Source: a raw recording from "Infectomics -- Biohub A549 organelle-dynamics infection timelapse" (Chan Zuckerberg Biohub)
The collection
Live A549 human lung adenocarcinoma cells carrying a fluorescent reporter are filmed over time on Mantis, a combined label-free and light-sheet microscope, to follow organelle dynamics during infection. With this marker there are 30 fields of Zika virus at MOI 5 (five wells) and 6 uninfected control fields (one well). Fields of one well can overlap, so they are not independent replicates.

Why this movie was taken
It is one field of the Zika set, not chosen for what it shows, and may be uneventful. Left panel: fluorescence, green = G3BP1 (a cytosolic protein that gathers in stress granules), magenta = pAL17 (viral infection reporter). From general knowledge, not the record, such flavivirus sensors are anchored in the endoplasmic reticulum and move into the nucleus once cut by the viral protease. Right panel: label-free phase of the same field, one plane. 55 frames, 30 min apart, 3 to 30 h after infection (taking the archive's 'hours post perturbation' as the first frame); 0.227 µm per pixel. Fluorescence is a projection that may not span the cells' whole depth, shown at gamma 0.7 with fixed contrast; the brightest parts can saturate. Bleaching, drift and focus are uncorrected.

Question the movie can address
Do the distributions of G3BP1 and the infection reporter, and the cells' appearance in phase, change over time after virus is added, and if so when and in which cells?

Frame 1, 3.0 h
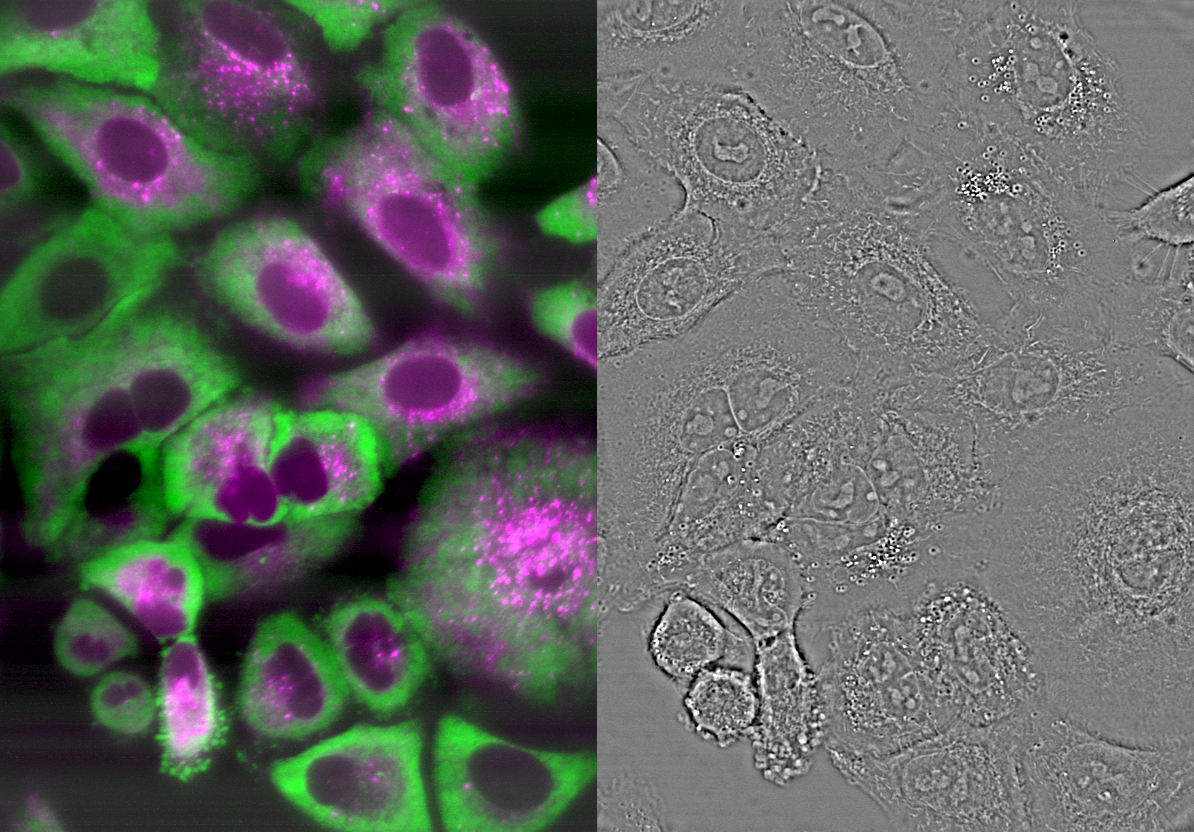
These A549 lung epithelial cells are at rest with respect to stress granules. G3BP1, an RNA-binding protein that condenses with stalled mRNAs when translation initiation is blocked, is spread smoothly through the cytosol and kept out of the nuclei, with no obvious granules. Its level varies from cell to cell, probably through uneven reporter expression and cell thickness.

Zika virus enters by endocytosis, and its genome is translated at the ER into a polyprotein cut partly by the viral NS2B-NS3 protease. If pAL17 works like other flavivirus sensors, that protease frees it to enter the nucleus. Here the reporter lies in perinuclear haze and puncta, perhaps ER plus Golgi or lysosomal material, but many nuclei already carry a moderate, uneven signal. At 3 h, substantial protease seems unlikely, so this is probably baseline leak or out-of-focus light; infection must be judged as a rise within each cell.

In phase, most cells are flat and spread, with intact nuclei and nucleoli, and some hold clusters of refractile droplets or vesicles. A few are compact and rounded, one with a knobbly surface and strong reporter signal; such early rounding may reflect prior stress or poor attachment rather than virus. The open questions are whether nuclear reporter rises, G3BP1 condenses, or cells deteriorate, and in what order.

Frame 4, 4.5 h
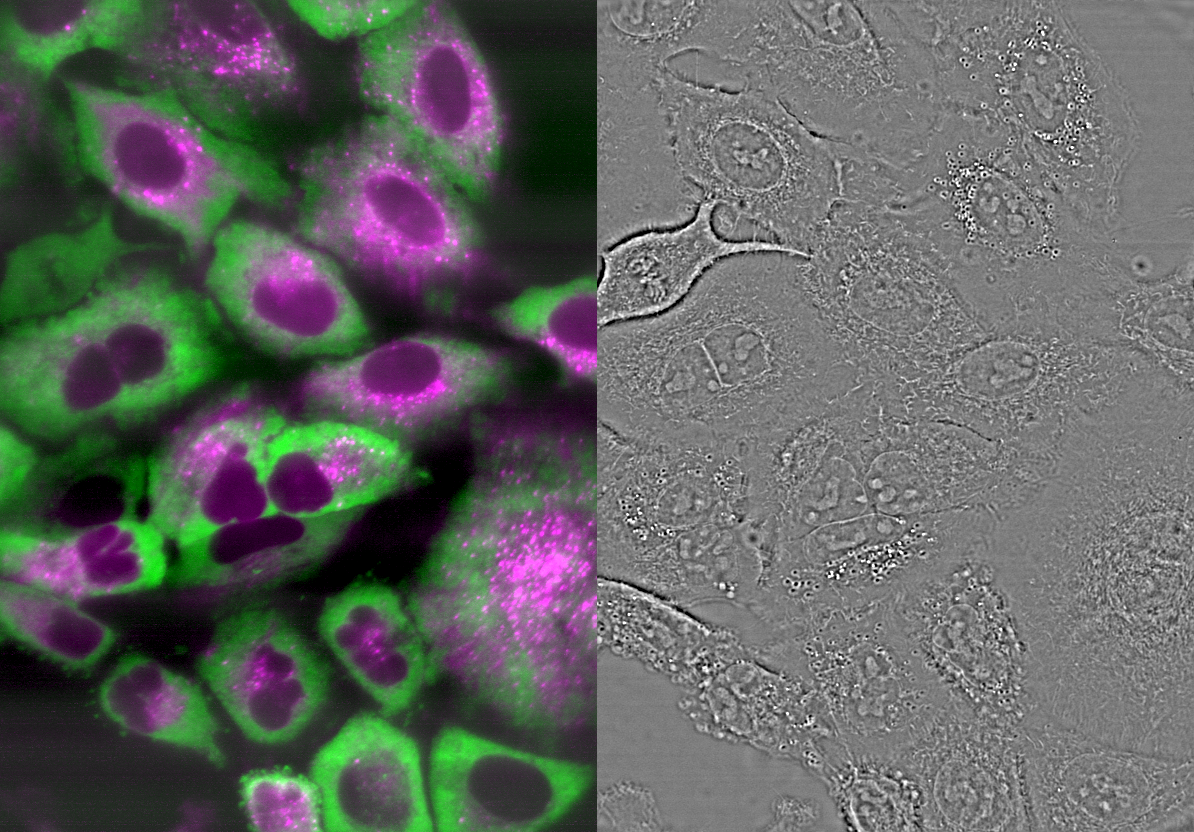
The culture is still remodelling its adhesion and shape, without a convincing infection response. The two small rounded cells flatten and elongate between 3.0 and 4.5 h, most of it within the first hour. Their matched size and adjacency suggest daughters respreading after a division completed before the movie, although late attachment is possible. The knobbly, reporter-rich cell also flattens, separates from its equally bright neighbour and crawls away, then is compact again at 4.5 h. My earlier suggestion that rounding meant prior stress now looks weaker, since these cells recover and move.

One spread cell beside the binucleate-looking cell contracts abruptly between 4.0 and 4.5 h, leaving tapered processes. Its G3BP1-free nucleus vanishes at the same time: G3BP1 now fills the cell except for a small dark central mass, probably condensed chromosomes. Nuclear envelope breakdown at mitotic entry therefore fits better than migration or stress.

G3BP1 stays diffuse elsewhere; its dots at the rims of compact cells probably fill small surface protrusions rather than mark stress granules. Reporter puncta shift around nuclei, but no nucleus shows a clear sustained rise, so protease activity is not yet evident.

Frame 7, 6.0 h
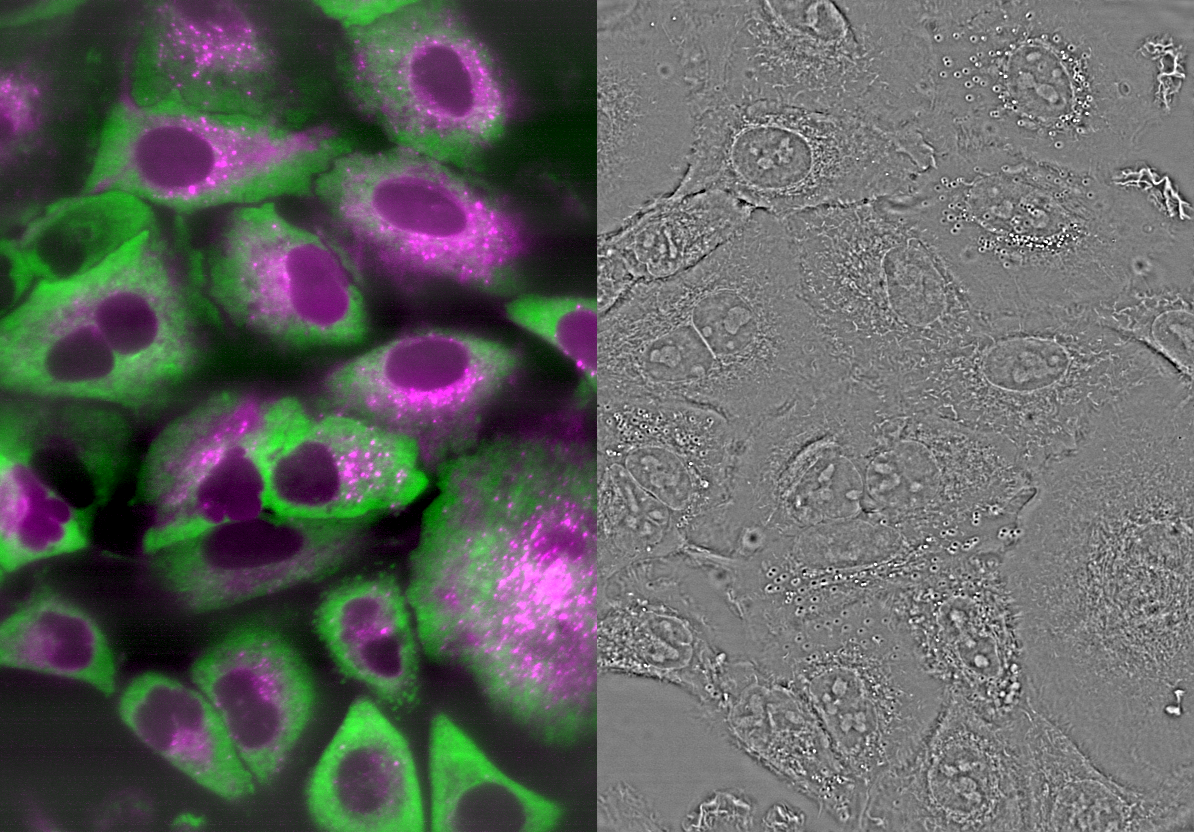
The culture stays motile and apparently healthy, and the contraction seen at 4.5 h proves to be a division. By 5.0 h two smaller cells meet at a bright furrow in phase where one stood, each with a small, dim G3BP1-free area; by 5.5 h both have re-formed distinct nuclei, and by 6.0 h they have flattened against the binucleate cell, one partly beyond the field edge. Rounding at this stage can therefore be mitosis rather than injury. The dividing cell carries almost no reporter, so it would be unable to report protease activity. The small paired cells also continue to flatten, and one settles against a neighbour, consistent with renewed adhesion. The compact, reporter-rich cell leaves the field by 5.0 h, so its fate is unknown.

Inside the cells, organelles are being repositioned. Refractile droplets redistribute around one nucleus and string out along an elongated cell, while the central cell's reporter-rich perinuclear region shifts to one side of its nucleus, perhaps reflecting microtubule-based transport and changing polarity.

G3BP1 remains diffuse, giving no sign of stress granules. Reporter puncta become more distinct in one G3BP1-rich cell, but its nucleus stays dim, and no nucleus shows a convincing sustained rise; reporter cleavage remains undemonstrated.

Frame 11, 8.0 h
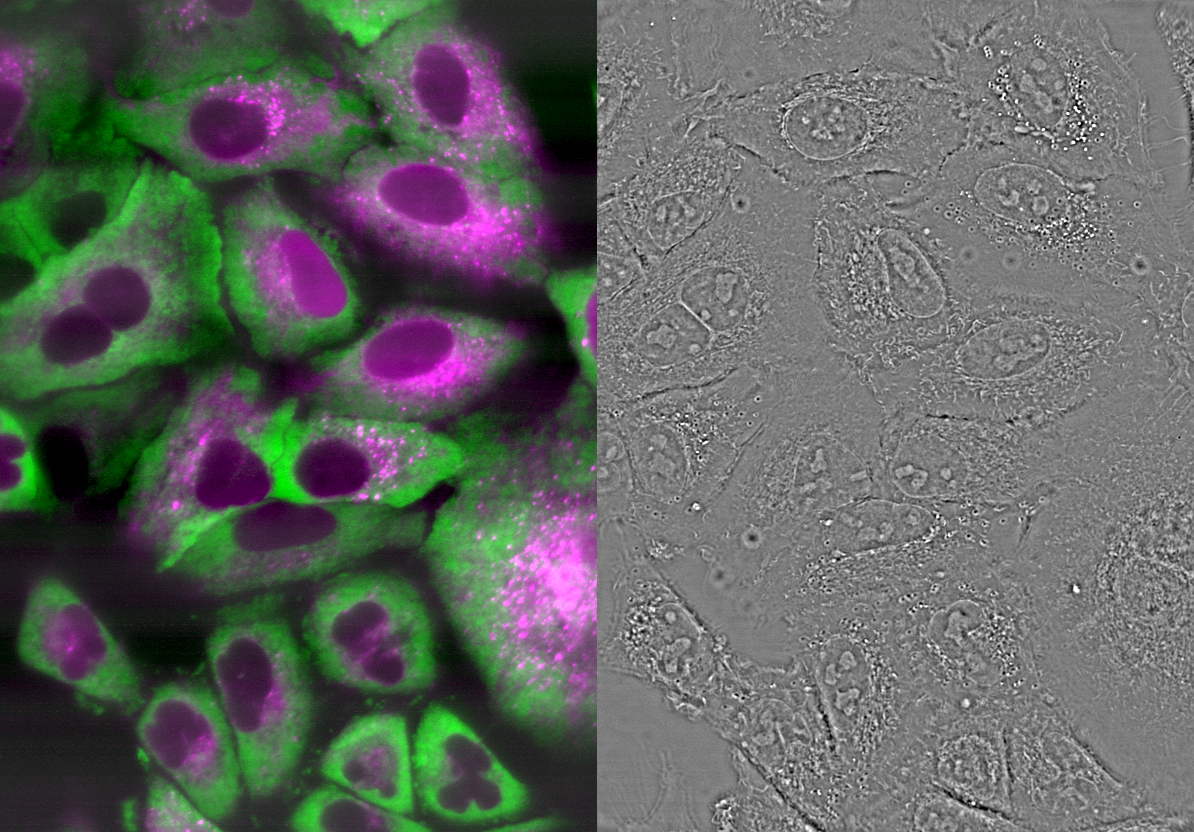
Two neighbouring cells near the lower edge divide, half an hour or so apart, while the culture otherwise stays healthy. At 6.5 h the right-hand cell has contracted onto retraction fibres and its G3BP1-free nucleus is gone, while its left neighbour is still spread but its nucleoli have faded, as in prophase. At 7.0 h a compact cell with a re-formed nucleus stands where the right-hand cell was dividing, and the left neighbour has become two joined, nucleus-free bodies, one blebbing, as expected around cytokinesis. By 7.5 h these too have nuclei. The two small cells flattening side by side are therefore probably one daughter from each division rather than sisters, though gaps and the field edge leave this unproven.

The first candidate reporter responses appear. The cell beside the binucleate one has a nucleus about a third brighter by 8.0 h than at 5.0 h on the display scale, and the neighbour just below it rises by a similar fraction, whereas the binucleate cell's nuclei stay dim. Early protease cleavage could do this, but so could a change in cell thickness or focus, so the rises must persist to count.

The binucleate cell meanwhile pushes a broad lamella toward that neighbour. G3BP1 remains diffuse, so no stress granules accompany these changes.

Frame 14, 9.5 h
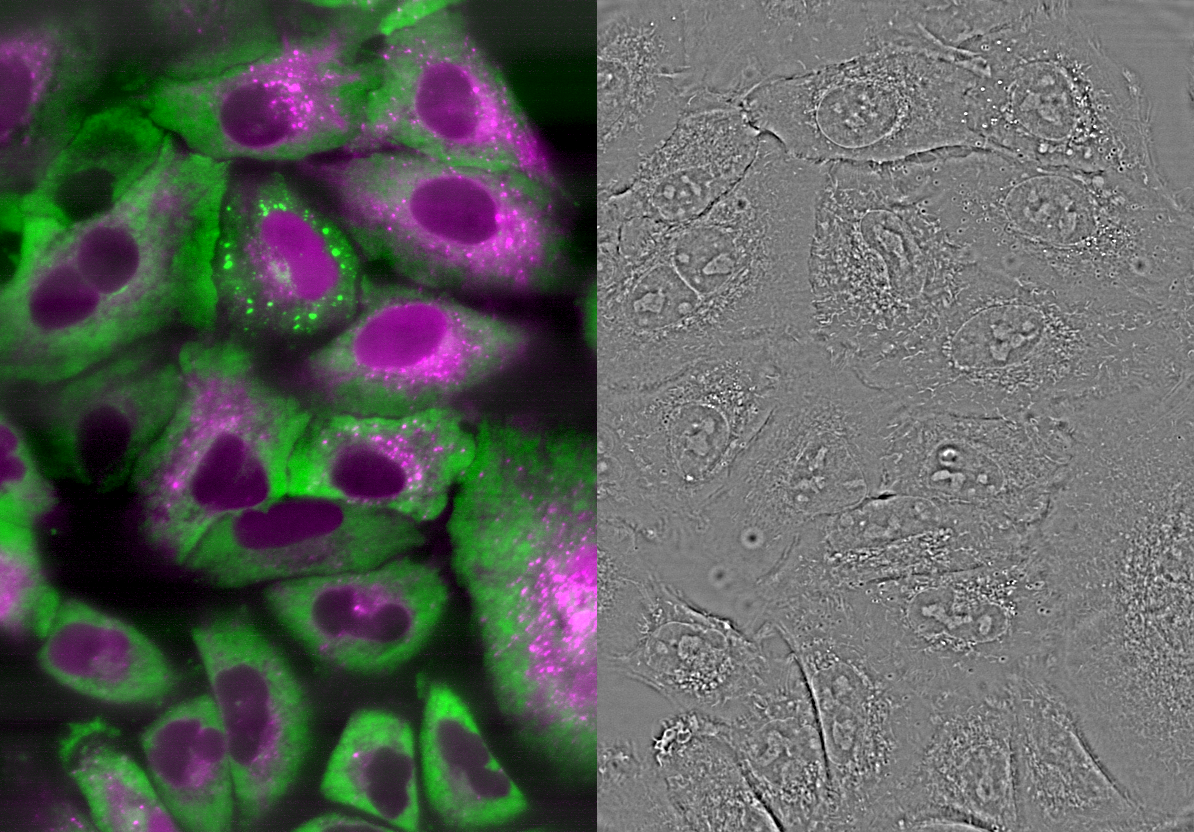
The first stress-granule-like response appears in the cell beside the binucleate one. Its G3BP1 is still diffuse at 8.5 h, but by 9.0 h it has condensed into many peripheral granules and the cytosol between them has dimmed, so existing protein has been gathered up rather than newly made. The granules persist at 9.5 h.

This is the same cell whose nuclear reporter had been rising, and the nucleus stays bright, which makes infection with protease activity more likely and a thickness or focus artefact less so. Viral double-stranded RNA is the likely trigger, but the route is open. PKR could block translation initiation through eIF2α and build true stress granules; yet A549 cells given synthetic double-stranded RNA form RNase L-dependent bodies, which also contain G3BP1, instead of canonical stress granules (PMC7008361). G3BP1 alone cannot tell them apart. By 9.5 h a G3BP1-containing patch lies in the nuclear indentation, perhaps at a replication site.

The cell stays attached and spread. The neighbour just below has a brightening nucleus without granules, making it a second candidate; the other cells keep G3BP1 diffuse.

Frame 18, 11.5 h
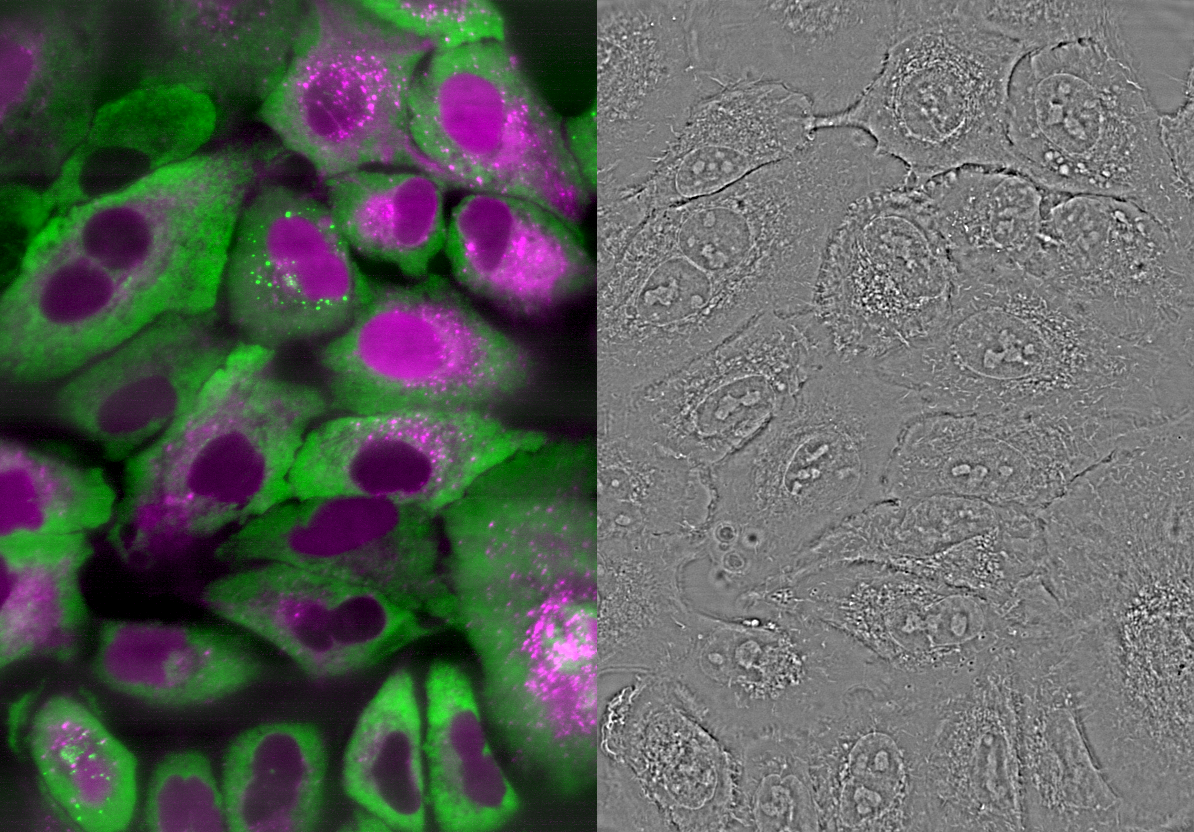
Stress-granule responses spread to more cells, but they are not uniformly durable. By 10.0 h G3BP1 condenses into many scattered granules in the very large flat cell and into a few in the reporter-rich cell near the lower edge. The large cell's granules thin from 11.0 h and are nearly gone by 11.5 h without obvious injury, so translation may have partly recovered. In the first responder, granules become smaller and gather nearer the nucleus while diffuse G3BP1 partly returns, suggesting partial disassembly.

The upper-right cell's nuclear reporter rises steadily from 10.5 h without granules, and the earlier second candidate stays bright and granule-free. Protease activity, if this reports it, therefore need not trigger visible granules.

The reporter-rich cell between them divides: spread at 10.5 h, it is contracted around two dark, probably chromosomal masses at 11.0 h and is two daughters by 11.5 h. One daughter nucleus is already bright, probably from re-imported reporter rather than new cleavage.

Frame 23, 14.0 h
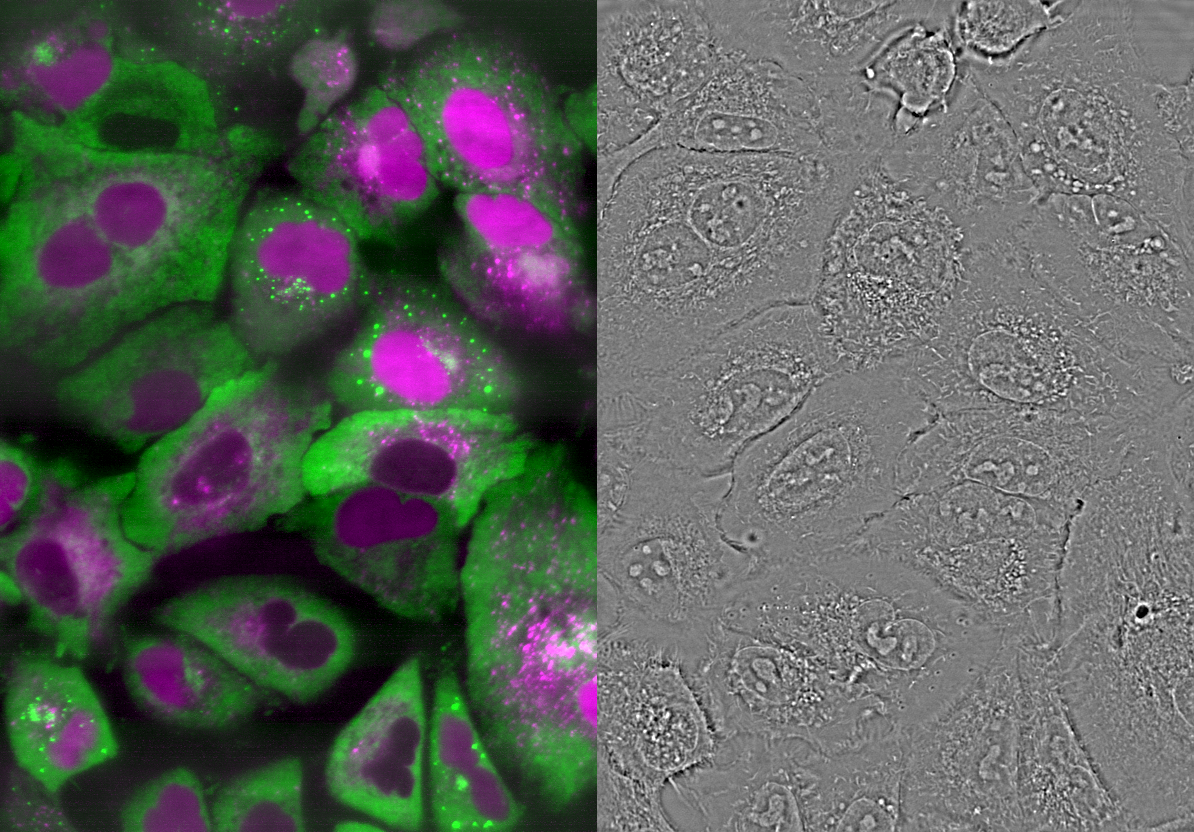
The second candidate now mounts a stress-granule response, hours after its nuclear reporter rose. G3BP1 is diffuse at 13.0 h, forms many small granules by 13.5 h, then fewer, larger ones at 14.0 h as the cytosol between them dims, consistent with rapid nucleation followed by fusion. So my 11.5 h point needs qualifying: protease activity may precede granules by a long delay rather than fail to trigger them. Probably viral RNA must first reach a sensing threshold.

One cell of the lower-edge pair forms granules by 12.0 h and keeps them, while its neighbour stays diffuse. The first responder retains small perinuclear granules and its indentation patch, suggesting sustained stress.

Both daughters' nuclei now stay bright, beyond simple re-import after mitosis, and the binucleate cell's two nuclei brighten together, a new candidate without granules.

The upper reporter-rich cell, whose nucleus was still dim, probably divides. At 13.5 h it has retracted into a spindle shape, G3BP1 fills its former nuclear area and only a small dark mass remains among the reporter puncta; at 14.0 h two rounded bodies lie side by side, one at the field edge.

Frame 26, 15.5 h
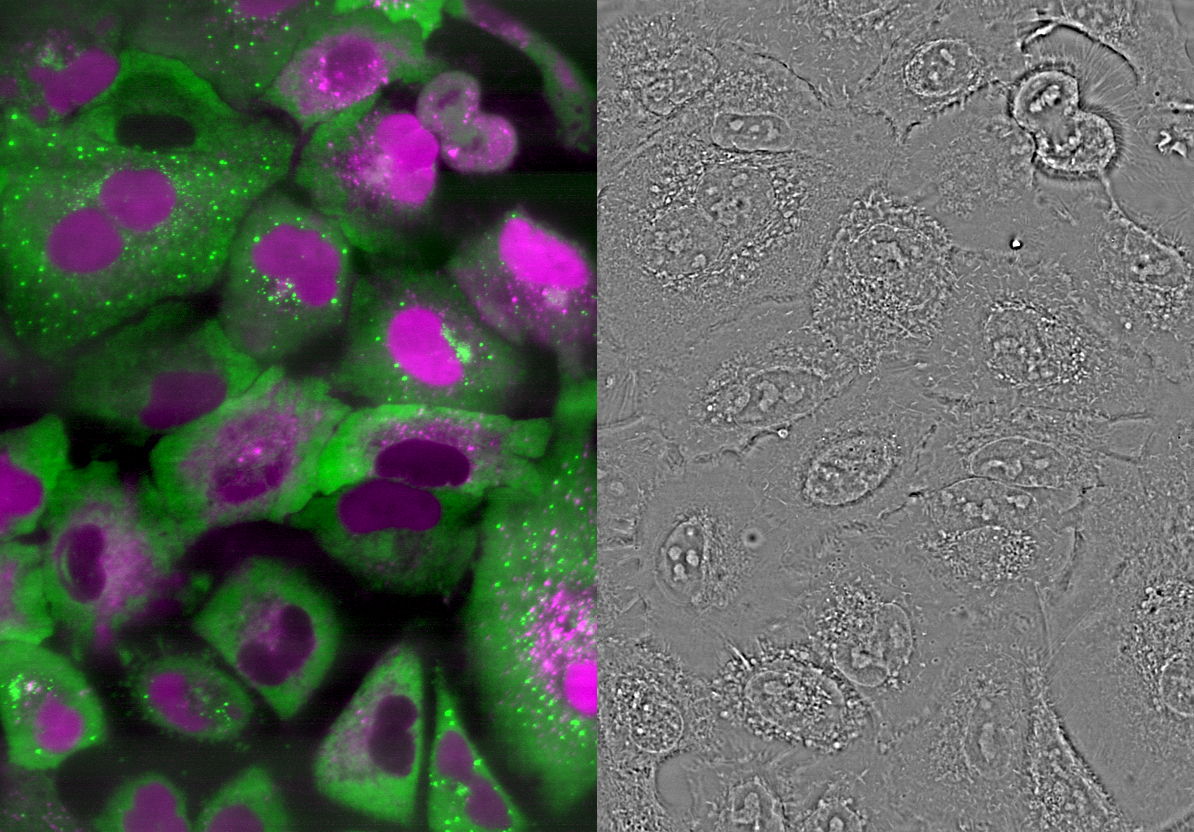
The binucleate cell now mounts a stress-granule response. Its G3BP1 is still essentially diffuse at 15.0 h but by 15.5 h has condensed into many small granules, after both nuclei had already brightened. This repeats the second candidate's order, so protease activity probably precedes the granules. One cell of the lower-left neighbouring pair gains small granules by 15.0 h.

The large flat cell rebuilds granules at 14.5 h after about three hours with almost none, so its recovery was temporary. In hepatitis C infection, stress granules cycle as GADD34 counteracts eIF2α phosphorylation (PMC4996823); something similar may occur here. The second candidate loses peripheral granules while a G3BP1 patch builds beside its nucleus, as in the first responder.

The bright-nucleus upper-right cell divides: by 15.0 h its reporter has spread cell-wide around two dark, probably separating chromosome masses, and two joined bodies follow at 15.5 h. Presumed infection therefore has not blocked mitosis.

The division of the upper reporter-rich cell is confirmed: at 14.5 h both bodies have respread, each with its own re-formed nucleus, one of them at the field edge. The nucleus of the fully visible daughter stays fairly dim.

